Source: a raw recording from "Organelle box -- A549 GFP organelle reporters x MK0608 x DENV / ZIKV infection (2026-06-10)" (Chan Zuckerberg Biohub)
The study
Live A549 human lung adenocarcinoma cells carry one GFP organelle marker and one mCherry virus reporter. Wells combine dengue, Zika or no infection with MK-0608, an inhibitor of viral genome replication, or its solvent DMSO, to compare organelles and reporter across conditions.

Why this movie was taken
It is one of 9 fields of the uninfected, DMSO-treated well 07, the control for infected and drug-treated wells. Nobody chose it for what it shows. Top left: GFP-G3BP1, a stress granule marker (maximum projection, perhaps not the cells' whole depth). Top right: label-free phase, one plane. Bottom left: mCherry pAL40, a dengue infection sensor; from general knowledge, such sensors are anchored in the endoplasmic reticulum and move into the nucleus when cut by viral protease. Bottom right: merge, GFP green, mCherry magenta. Four frames, at 0, 6, 12 and 18 h after the first; no virus was added here. Spinning-disk confocal, 0.352 µm per pixel. Fluorescence is shown with fixed contrast and gamma 0.7, and the brightest parts can saturate; bleaching, drift and focus are uncorrected. Cells can move, divide or detach unseen between frames.

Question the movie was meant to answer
Without virus or drug, how are G3BP1 and the sensor distributed, and do they or the cells change over 18 h?

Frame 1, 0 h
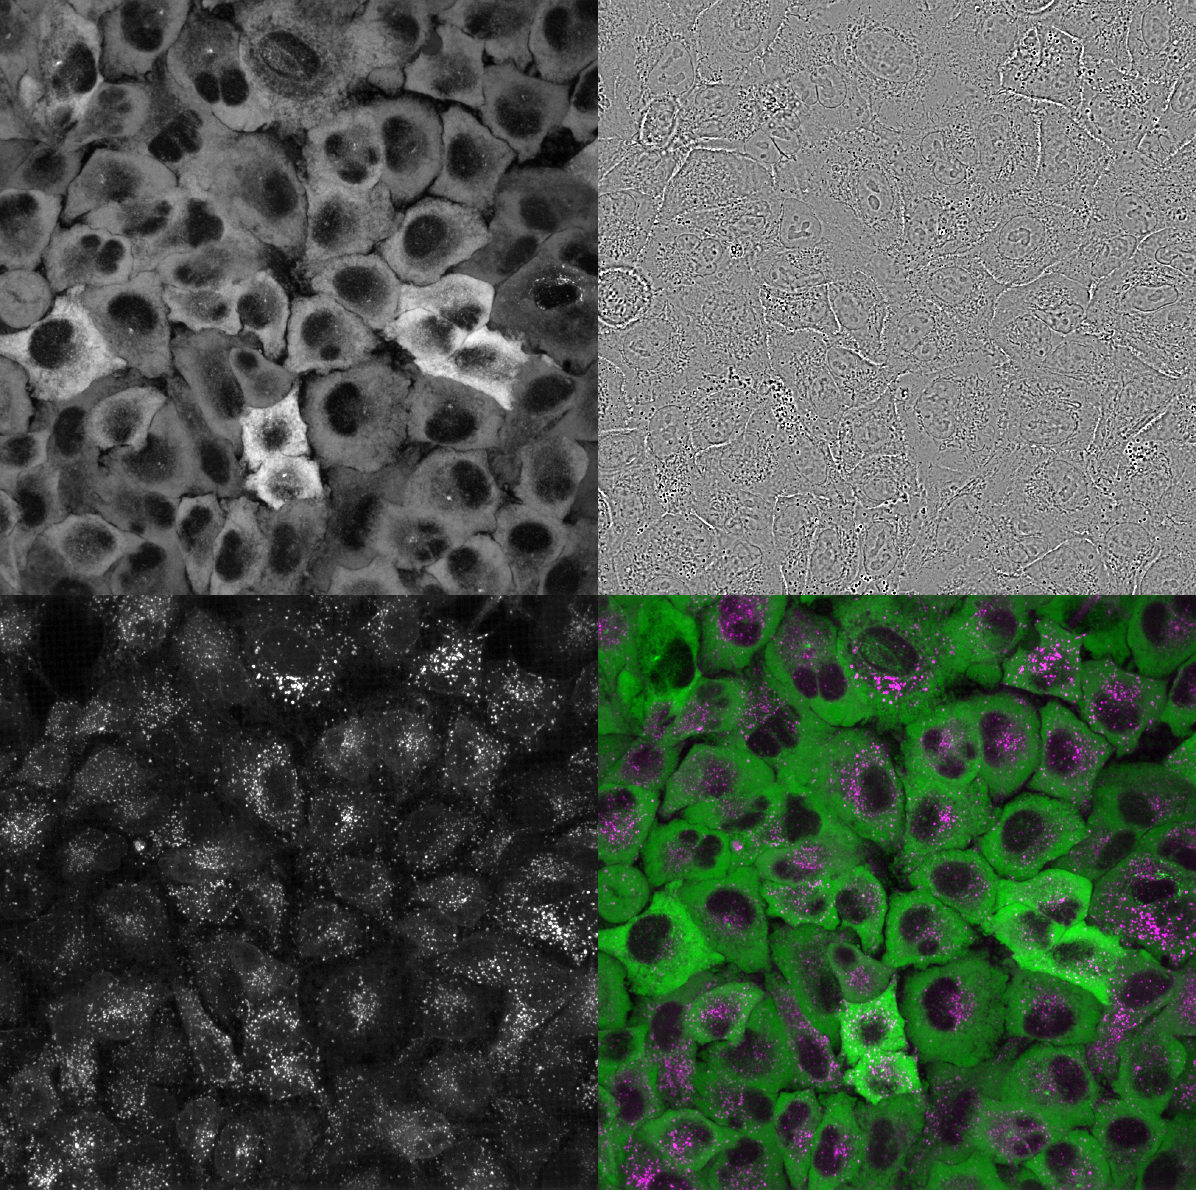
These A549 cells form a nearly confluent epithelial sheet and appear largely unstressed. G3BP1 is a cytosolic RNA-binding protein. When stress stalls translation, it normally condenses with the released mRNAs into stress granules. Here it is spread through the cytoplasm and mostly excluded from nuclei, so most mRNA is probably still being translated. A few neighbouring cells carry much more GFP-G3BP1, probably from uneven transgene expression, yet it stays mainly diffuse even there. Small puncta occur in scattered cells, most clearly around a nucleus at the sheet's right edge. They do not coincide with the sensor's puncta, so small granules or aggregates are likelier than sensor-holding lysosomes.

The dengue sensor should stay tethered to ER until viral protease frees it to enter the nucleus. Faint mCherry rims outline many nuclei without filling them, as expected of an intact sensor in the nuclear envelope, which is continuous with ER. However, most of its signal is cytoplasmic puncta, often clustered near the nucleus. Because mCherry resists acid and proteolysis, these are probably lysosomes holding turned-over reporter, though aggregates are possible.

Several cells have lobed or multiple nuclei, consistent with the irregular genomes of this cancer line. One rounded cell at the left edge has no dark nucleus, only a thin central bar low in G3BP1 and in sensor. This is probably a metaphase plate seen edge-on, so the sheet is still proliferating. The next 18 h will test whether this baseline holds without virus or drug.

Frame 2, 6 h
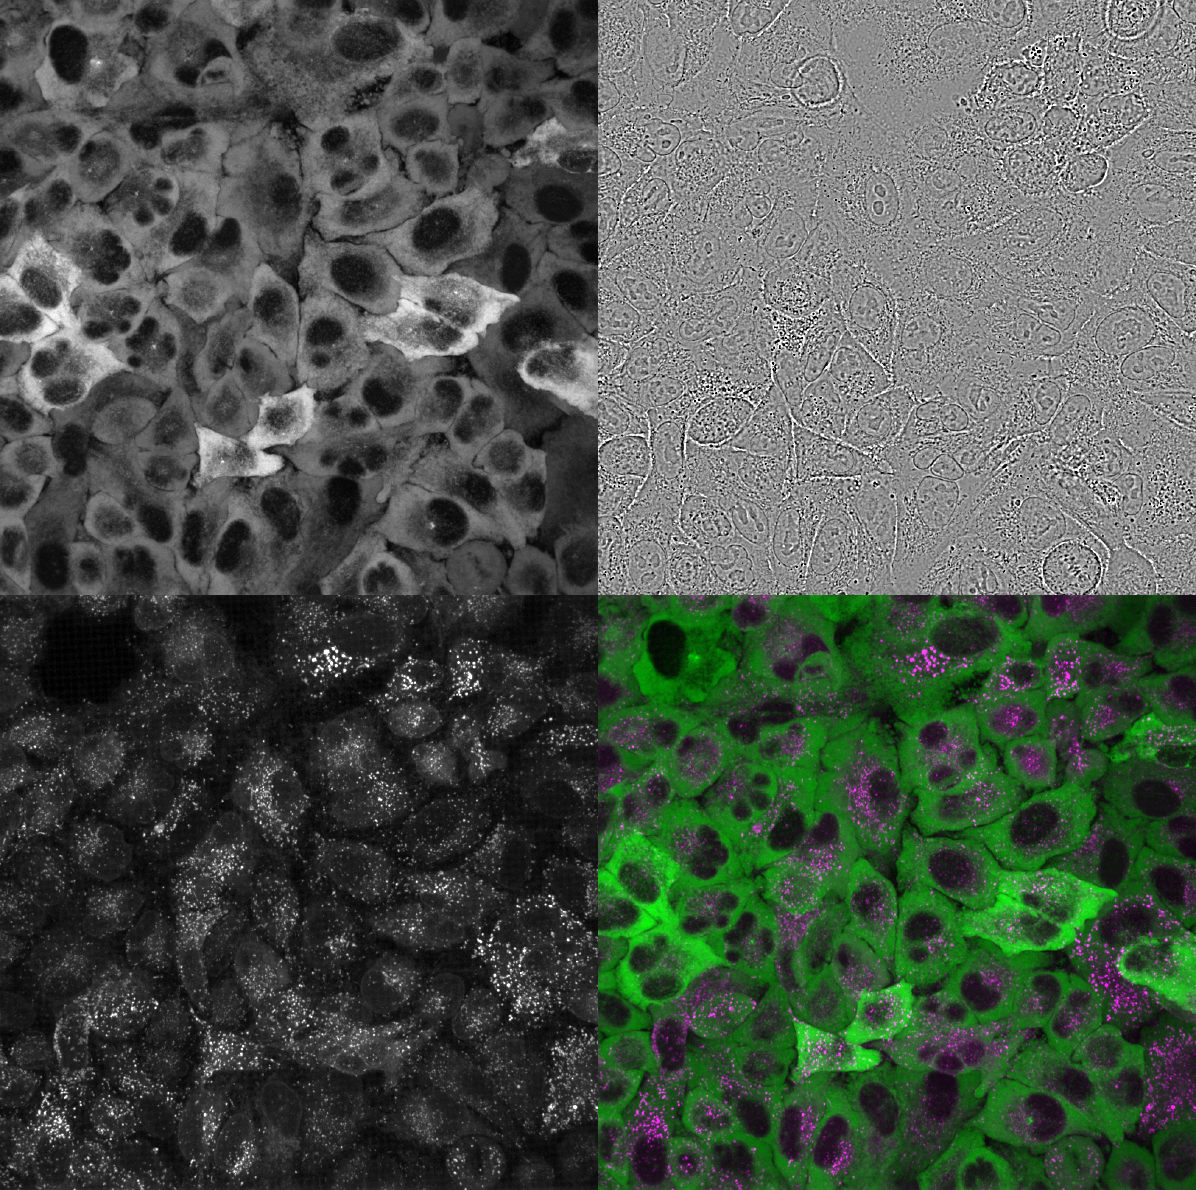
The cells keep remodelling the sheet without any visible stress response or sensor activation. The two lower G3BP1-rich cells have moved and changed from blocky to angular, pointed shapes. Of the three touching G3BP1-rich cells on the right, two still touch. The third has probably crawled about 20 µm to become the bright cell at the right edge, so the monolayer remains motile despite crowding. More G3BP1-rich cells also lie at the left edge, probably through migration, though division could contribute.

G3BP1 remains diffuse and cytoplasmic. The ring of puncta seen around a right-edge nucleus is no longer evident around any nucleus there, but cells have shifted and overlap, so dissolution cannot be told from movement. The sensor stays in puncta and faint nuclear rims, as expected without viral protease. One upper-left cell has G3BP1 but essentially no sensor at both times, probably reflecting uneven transgene expression.

A rounded cell near the lower edge is very probably in metaphase. A bar low in G3BP1 crosses its middle, with a line of dark bodies along it in phase, and the sensor puncta lie on either side of a clear central zone. In other human cells the spindle likewise sits in a zone cleared of ER and organelles (PMC9066052). Several cells on the left have strongly lobed or multiple nuclei, possibly after faulty divisions, though no faulty division was caught here.

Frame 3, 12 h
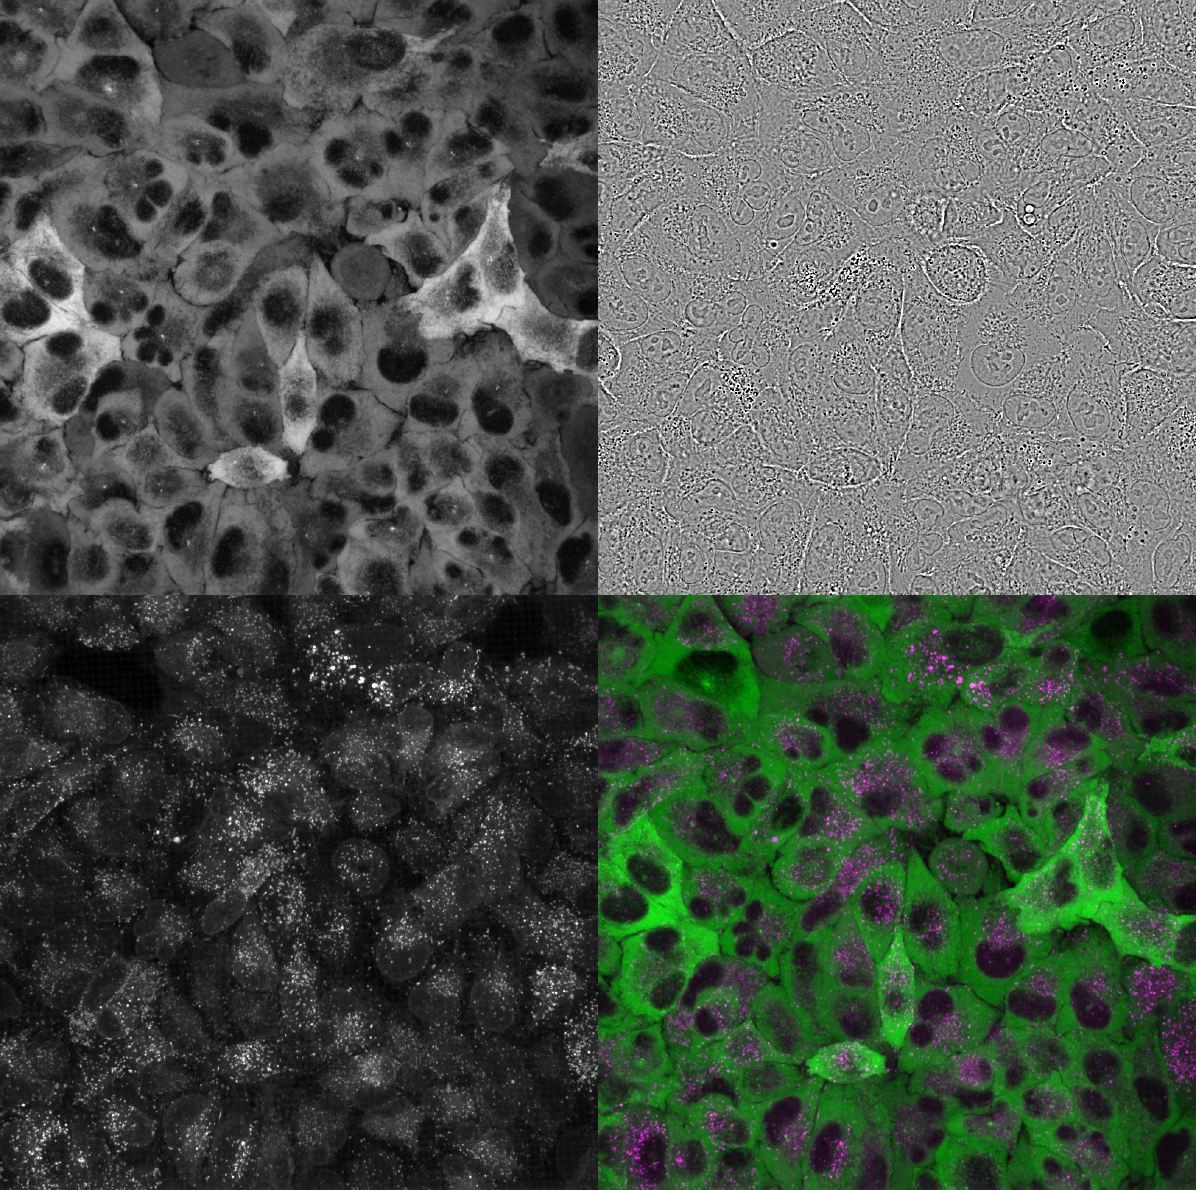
The sheet keeps rearranging at full crowding, and neither reporter signals stress or protease activity. The lower two G3BP1-rich cells narrow from angular shapes to tapered spindles and now meet, at most, near their tips, probably as crawling and neighbours' pushing reshape them. The right-hand pair has extended upward, and another G3BP1-rich cell, probably the one at the right edge earlier, now touches it.

G3BP1 stays diffuse. Several cells hold one or two bright dots beside the nucleus or among its lobes; one persists in the sensor-poor upper-left cell. So few, central, lasting dots suggest centrosome-associated or aggregated material more than stress granules, which are usually numerous and scattered.

The sensor remains in puncta and thin nuclear rims, without filling nuclei. The large puncta of an upper cell now form a looser cluster, probably by lysosome movement, with a second cluster beside it that may belong to a neighbour.

A newly rounded central cell without a dark nucleus is probably in mitosis: its sensor puncta ring a small clear centre, as expected if the chromosome plate is seen end-on. The earlier lower-edge cell is no longer round there, which fits a completed division, but daughters cannot be identified.

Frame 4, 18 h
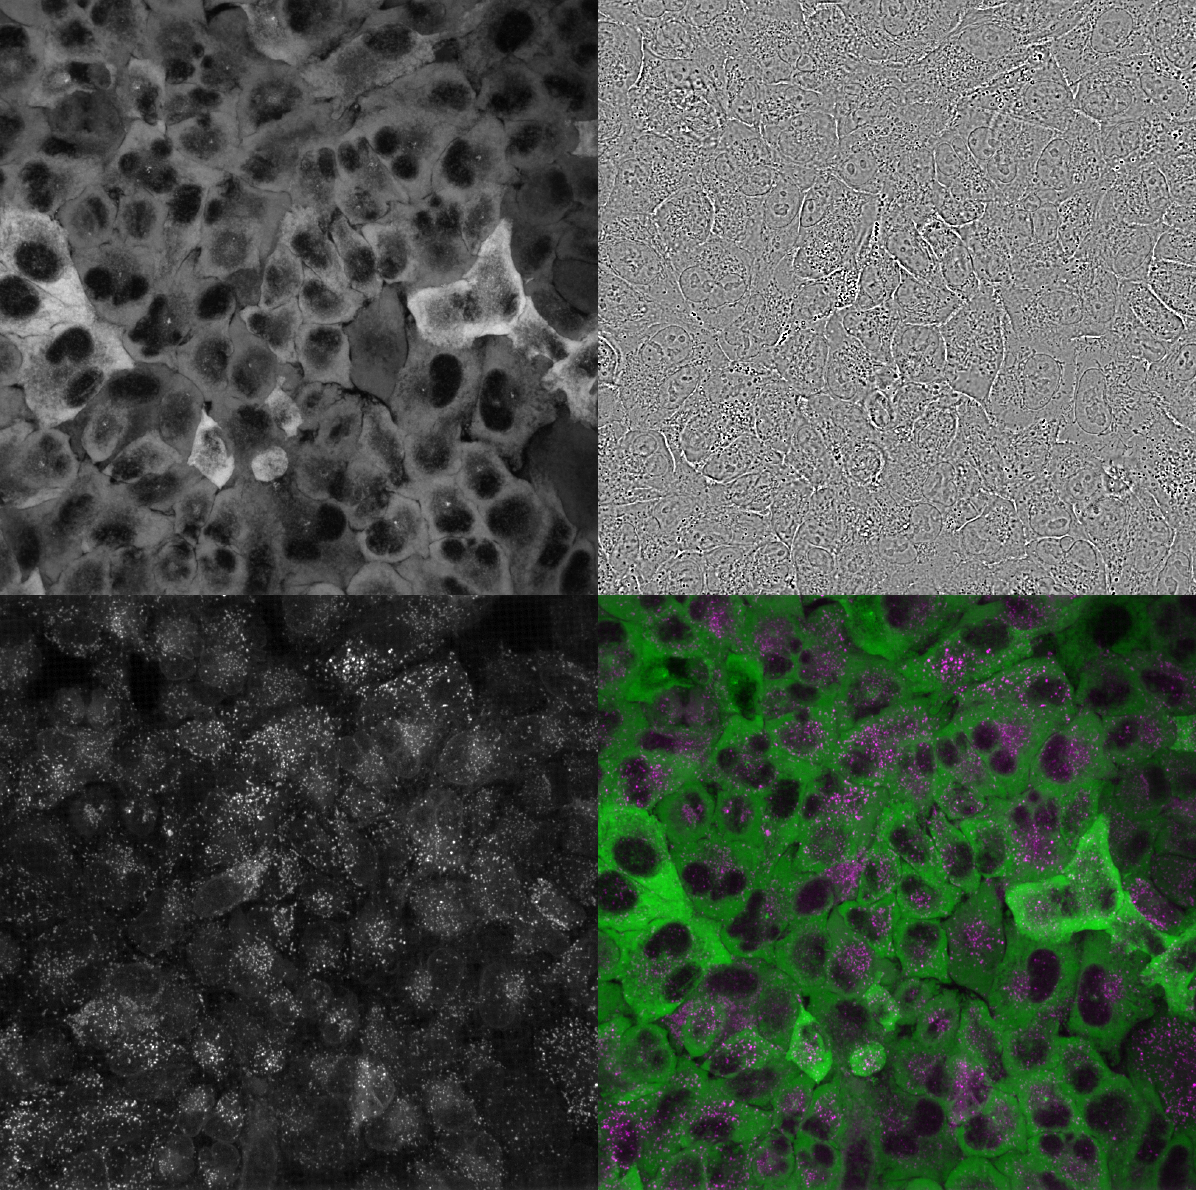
The untreated sheet is proliferating, with neither reporter signalling stress or infection. In the upper left, a dim rounded cell is very probably in late division: notches pinch its G3BP1 outline from two opposite sides, and its sensor is split into two lobes about 11 µm wide, as in cytokinesis. The sheet also holds clearly more, smaller cells than at the start, although migration may contribute.

In the lower sheet, one of the two G3BP1-rich spindle cells remains, about as large as before (near 250 µm²). The other is replaced by two near-equal cells, one nearly round and each about 110 µm², with similar G3BP1 levels. Division is the likeliest explanation, since daughters would share the high GFP, though an arrival from elsewhere is possible. Likewise, two sensor-poor cells now lie where one lay in the upper left, each with a bright perinuclear G3BP1 dot, perhaps sisters inheriting its weak sensor expression.

The rounded central cell is gone, and a dim, flattened cell without a clear dark nucleus lies nearby. It may be that cell re-spread, so a missing dark nucleus without rounding or a plate does not identify mitosis.

The binucleate G3BP1-rich cell on the left keeps both nuclei, so it is stably binucleate. G3BP1 remains diffuse with sparse perinuclear dots, and the sensor remains in puncta and faint nuclear rims without general nuclear entry, so the control baseline holds over 18 h.

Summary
The A549 cells maintain a crowded, mobile, proliferating epithelial sheet whose reporters stay broadly in their resting states. G3BP1, an RNA-binding protein that condenses with untranslated mRNAs during stress, remains mostly diffuse in the cytoplasm from 0 to 18 h, so most translation is probably undisturbed. The dengue sensor stays in cytoplasmic puncta and faint nuclear-envelope rims, without general entry into nuclei, as expected when no viral protease cuts it.

The cells themselves change much more. G3BP1-rich cells reshape and change neighbours by 6 h. Two in the lower sheet taper into spindles by 12 h; by 18 h one remains and two near-equal smaller cells replace the other, probably after a division. Rounded cells at 0 and 6 h show a central bar like a metaphase plate, one at 12 h has sensor puncta ringing a clear centre, and one at 18 h appears to be pinching in two. Chromosomes and spindle are unmarked, but together these make proliferation very likely, and cells are clearly smaller and more numerous by 18 h. Its rate is unknown because cells also migrate. Many cells have lobed or multiple nuclei, and one binucleate G3BP1-rich cell keeps both from 6 to 18 h.

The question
The movie answers this well for one field. All four frames show G3BP1 mostly diffuse and outside nuclei, with uneven expression and only sparse dots, and no sheet-wide granule response; a dengue-infected DMSO field of the same experiment has several cells full of bright G3BP1 granules at 18 h. Sensor in nuclei stays at 0.7 to 0.8 of the level around them, whereas in that infected field the ratio rises from about 0.9 to 10. The cells move, change shape and divide, and the sheet stays intact; comparing 0 with 18 h shows this best. Brief granules could come and go within a 6 h gap. Mean GFP falls about 15% and the brightest sensor puncta weaken by 18 h, as in other fields of this well, but bleaching or focus could explain both. One field cannot represent the well.

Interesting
1. Many cells have multilobed or clustered nuclei (clear at 6 and 12 h). This may reflect failed cytokinesis or faulty chromosome segregation. I am confident of the shapes but not the cause. Imaging a histone and a lamin marker every few minutes would show how they arise.

2. Sparse G3BP1 dots sit beside nuclei; one persists from 0 h in the sensor-poor upper-left cell, and both possible sisters carry one at 18 h. These dots have no mCherry signal, so sensor bleed-through is excluded and broad autofluorescence is unlikely. They could be centrosomal material or aggregates. Confidence in persistence is moderate, in identity low. Staining for pericentrin and LAMP1, parental cells and cycloheximide, which dissolves stress granules, would discriminate.

3. The sensor is mainly punctate, probably because lysosomes retain its mCherry (moderate confidence); in other mammalian cells, proteolysis-resistant red fluorescent protein accumulates in lysosomes under basal conditions (PMC9385206). The remaining haze often ends in a thin nuclear rim. An elongated nucleus left of centre shows this best at 12 and 18 h, with an interior dimmer than its rim, which fits sensor in the nuclear envelope rather than leakage into the nucleus (moderate confidence). Lysosome and lamin markers, single optical sections and an uncleavable sensor would test both.

